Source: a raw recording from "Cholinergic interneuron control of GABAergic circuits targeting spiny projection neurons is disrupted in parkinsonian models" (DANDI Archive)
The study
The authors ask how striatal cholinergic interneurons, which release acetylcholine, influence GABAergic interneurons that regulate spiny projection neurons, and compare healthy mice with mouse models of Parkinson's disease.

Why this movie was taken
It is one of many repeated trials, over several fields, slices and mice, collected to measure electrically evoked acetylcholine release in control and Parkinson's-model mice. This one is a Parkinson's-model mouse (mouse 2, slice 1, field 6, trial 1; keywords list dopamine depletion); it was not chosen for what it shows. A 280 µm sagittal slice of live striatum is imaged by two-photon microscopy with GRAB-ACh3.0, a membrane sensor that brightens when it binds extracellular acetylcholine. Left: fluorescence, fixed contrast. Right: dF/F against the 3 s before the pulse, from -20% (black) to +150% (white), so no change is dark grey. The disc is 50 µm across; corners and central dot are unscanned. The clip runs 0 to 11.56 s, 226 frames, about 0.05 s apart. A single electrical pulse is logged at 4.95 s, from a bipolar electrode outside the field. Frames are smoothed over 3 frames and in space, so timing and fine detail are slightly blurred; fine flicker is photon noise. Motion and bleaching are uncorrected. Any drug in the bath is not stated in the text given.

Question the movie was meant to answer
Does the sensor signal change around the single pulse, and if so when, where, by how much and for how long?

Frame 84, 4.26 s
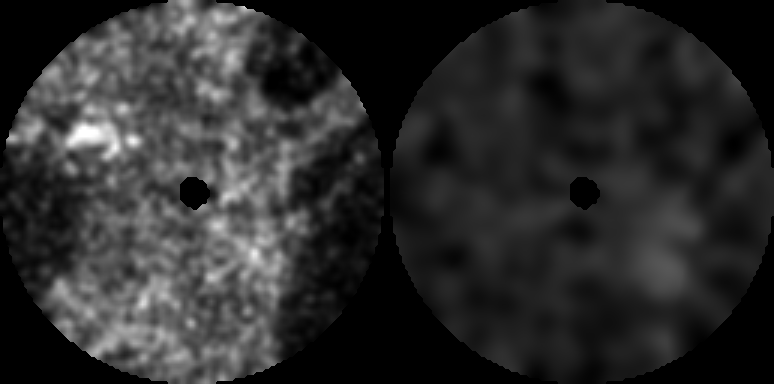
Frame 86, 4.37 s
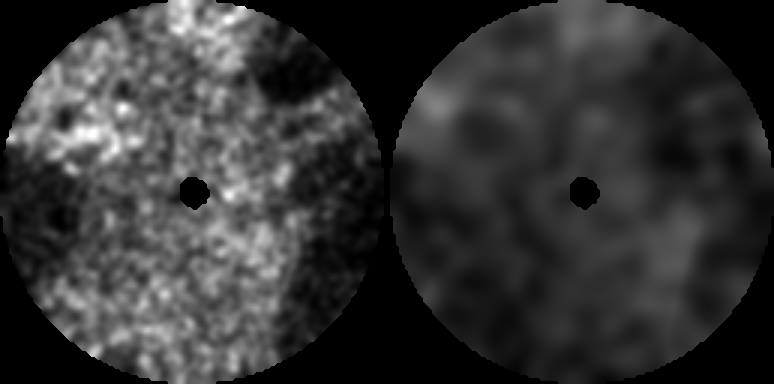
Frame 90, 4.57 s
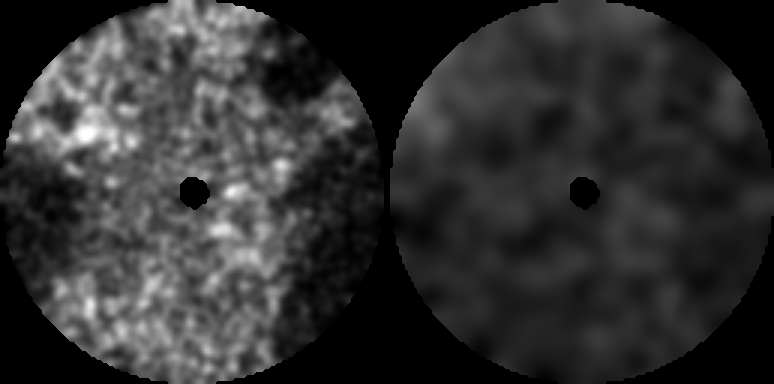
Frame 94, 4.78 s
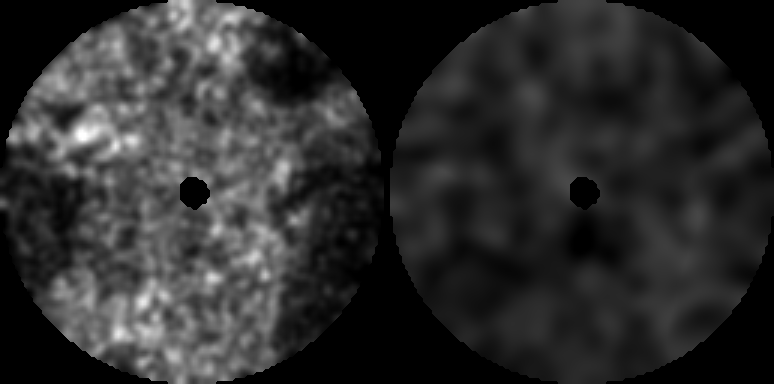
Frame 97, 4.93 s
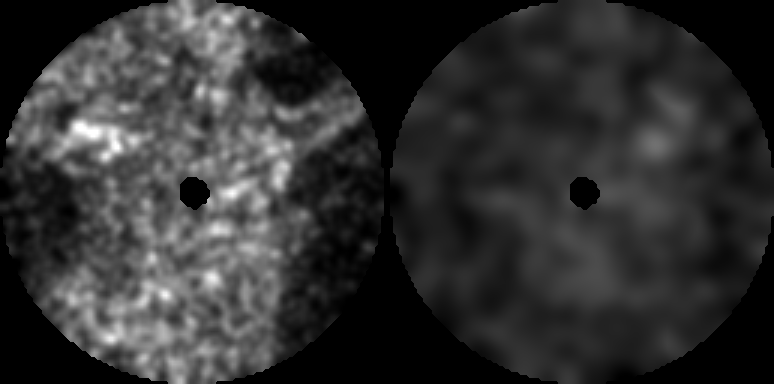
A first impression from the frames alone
Patchy multi-site acetylcholine rise about 0.7 s before the logged pulse. Seen: dF/F lifts from 4.26 s, exceeds 10% in more than half of the neuropil at 4.37 s with patches of about 30-55%, and decays smoothly until about 4.88 s. Dim-area outlines hold, and gains are not paired with losses. Inference: cholinergic axons co-released without the logged stimulus, from one branching axon or several axons. The background does not predict such synchrony. In other work nicotinic coupling and network drive can synchronise striatal interneurons. According to the summary, another trial of this mouse has a smaller rise at a similar time, so an unlogged trigger, such as a shutter or test pulse, must be excluded.

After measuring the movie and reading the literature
Acetylcholine rise two-thirds of a second before pulse
In 2 of 6 brain-slice recordings, both from one dopamine-depleted mouse, the acetylcholine signal rose briefly about 0.67 s before the logged electrical pulse, and because the two times nearly match, a hidden trigger is as plausible as spontaneous release.

What is missing comes first: there is no stimulator or shutter trace, no blocker and no binding-dead sensor, so the cause of this event cannot be settled here. 

What is seen: acetylcholine sensor fluorescence rises before the logged pulse in 2 of 6 movies, both from one Parkinson's-model mouse. In the main movie it is flat until frame 83, climbs over frames 84-86 to about +15%, and falls until frame 95. Decay, 0.37 s, is like the evoked 0.40 s. Three patches of 65-93 um2 reach 36-44%; the second movie has one patch of about 181 um2 at 39%. Shift is negligible, and gain grows with resting fluorescence, so uniform stray light does not fit. Smoothing over three frames cannot create it. I infer local acetylcholine release. 

The patches look sequential, but evoked responses in all 6 movies also start later at the edge, and scanning was spiral. The inner ring of the main movie does not fit that order, so propagation is neither shown nor fully excluded.

The cause divides the evidence. With the same pixels used for both, the event leads the pulse response by 12.5-13.8 frames in one movie and 13.0-13.4 in the other. A chance match within half to one frame is about 1-2% likely, and no other multi-block event was found. That favours a hidden trial-locked trigger. Against it, 4 of 6 movies lack the event, although an injected half-size copy is detected in each of them; the event maps do not match the evoked maps; and on the trial clock the two onsets differ by about 22 ms, roughly 3 SD from exact locking. One marginal block in another mouse at the same time points the other way. I put a trigger at about 50% and spontaneous release at about 45%. Network synchrony is not needed, and a link to dopamine depletion is untested: the other PD-model mouse had 0 of 2, the control 0 of 1.

The source passages I read do not report such events. Its F0 is the second before the pulse, which contains the event in these 2 movies; my whole-disc estimate of the evoked peak falls from 0.22 to 0.15 and from 0.94 to 0.86. Any effect on its conclusions is unknown.

The nearest paper opened reports spontaneous dopamine events in striatal slices and acetylcholine waves in awake mice. A local unstimulated acetylcholine event in a slice was not found, within a limited open-access search. 

The deciding check is to tabulate pre-pulse event times across all trials and inspect stimulator and shutter commands near 4.26 s.

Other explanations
1) Spontaneous co-release from one branching cholinergic axon, or a few synchronous axons, matching in time by chance: about 45%. For: cholinergic interneurons fire by themselves in slices (established); absent in 4 of 6 movies; map differs from evoked; onsets not exactly equal on the trial clock. Against: near-identical lead in two slices and no other multi-block event in the quiet windows. 
2) Network synchronisation through nicotinic or GABAergic coupling: a sub-case of 1, under 10%. For: one interneuron can pause several neighbours, often followed by raised firing. Against: one axon can serve three patches in 50 um; no blocker was tested. 
3) Light leak, gain step, motion, focus or bleaching: under 5%. Against: gain depends on resting fluorescence, dim zones stay flat, local patches, negligible lateral shift, decay like the evoked response. A local focus change was not measured directly. 
4) Travelling wave: not supported; most of the delay is what the scan order gives, with the exceptions stated in the observation.

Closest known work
Nearest, opened: PMC10611775 (passages): spontaneous dopamine events, about one per minute, in two-photon imaged striatal slices, and acetylcholine waves in vivo with GRAB-ACh3.0. Same: striatum, local unstimulated events. Differs: the slice events are dopamine; the acetylcholine waves are in awake mice over larger distances. What is left as new: a local acetylcholine transient seen directly in a slice without a logged stimulus, in 2 of 6 movies of one mouse, cause unknown. 
PMC7547109 (passages): one interneuron spike pauses several neighbours, often followed by raised firing; electrophysiology only. 
PMC12674127 (passages): same sensor, similar stimulation, evoked acetylcholine increased in 6-OHDA mice; no pre-pulse event in the passages. 
PMC13449880 (passages): evoked GRAB-ACh3.0 in slices; no spontaneous events in the passages. 
PMC8878708 (passages): review of cholinergic release in space and time. 
PMC11976267, PMC12631321 (keyword passages): no matching event. 
PMC6338468 (not opened, abstract opening): synchronous cholinergic neuropil activity in moving mice.

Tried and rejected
Propagation: not claimed; evoked responses have a similar edge delay, though the inner ring of the main movie and the slightly larger spread in rec_16208108 do not fit a pure scan effect. Release-site depression: a first map gave partial r -0.29 and -0.36, but the subtraction builds in a negative link; decay-corrected partial r is -0.07 and -0.25. The main movie is well inside its rotation null; rec_16208108 (r -0.07) lies about 1.5 SD below its null, so weak, not claimed. Uniform light leak: rejected. A small deflection at 4.26 s in the other four movies: none over several blocks; one marginal block in rec_16208065 (z 4.6). Positive control: the event injected at full size gives z 8.0-12.2, at half size 5.2-7.0, at quarter size 3.5-5.4, near noise. Other spontaneous events: a single-block step, z 5.7, in the control at 7.66 s, and a small whole-disc step of 0.035 in rec_16208120 at 8.73 s, both too small to class. My earlier lead figures (0.668 and 0.685 s) took pre-event times from active pixels but pulse times from whole rings; the same-pixel figures of a check replace them.

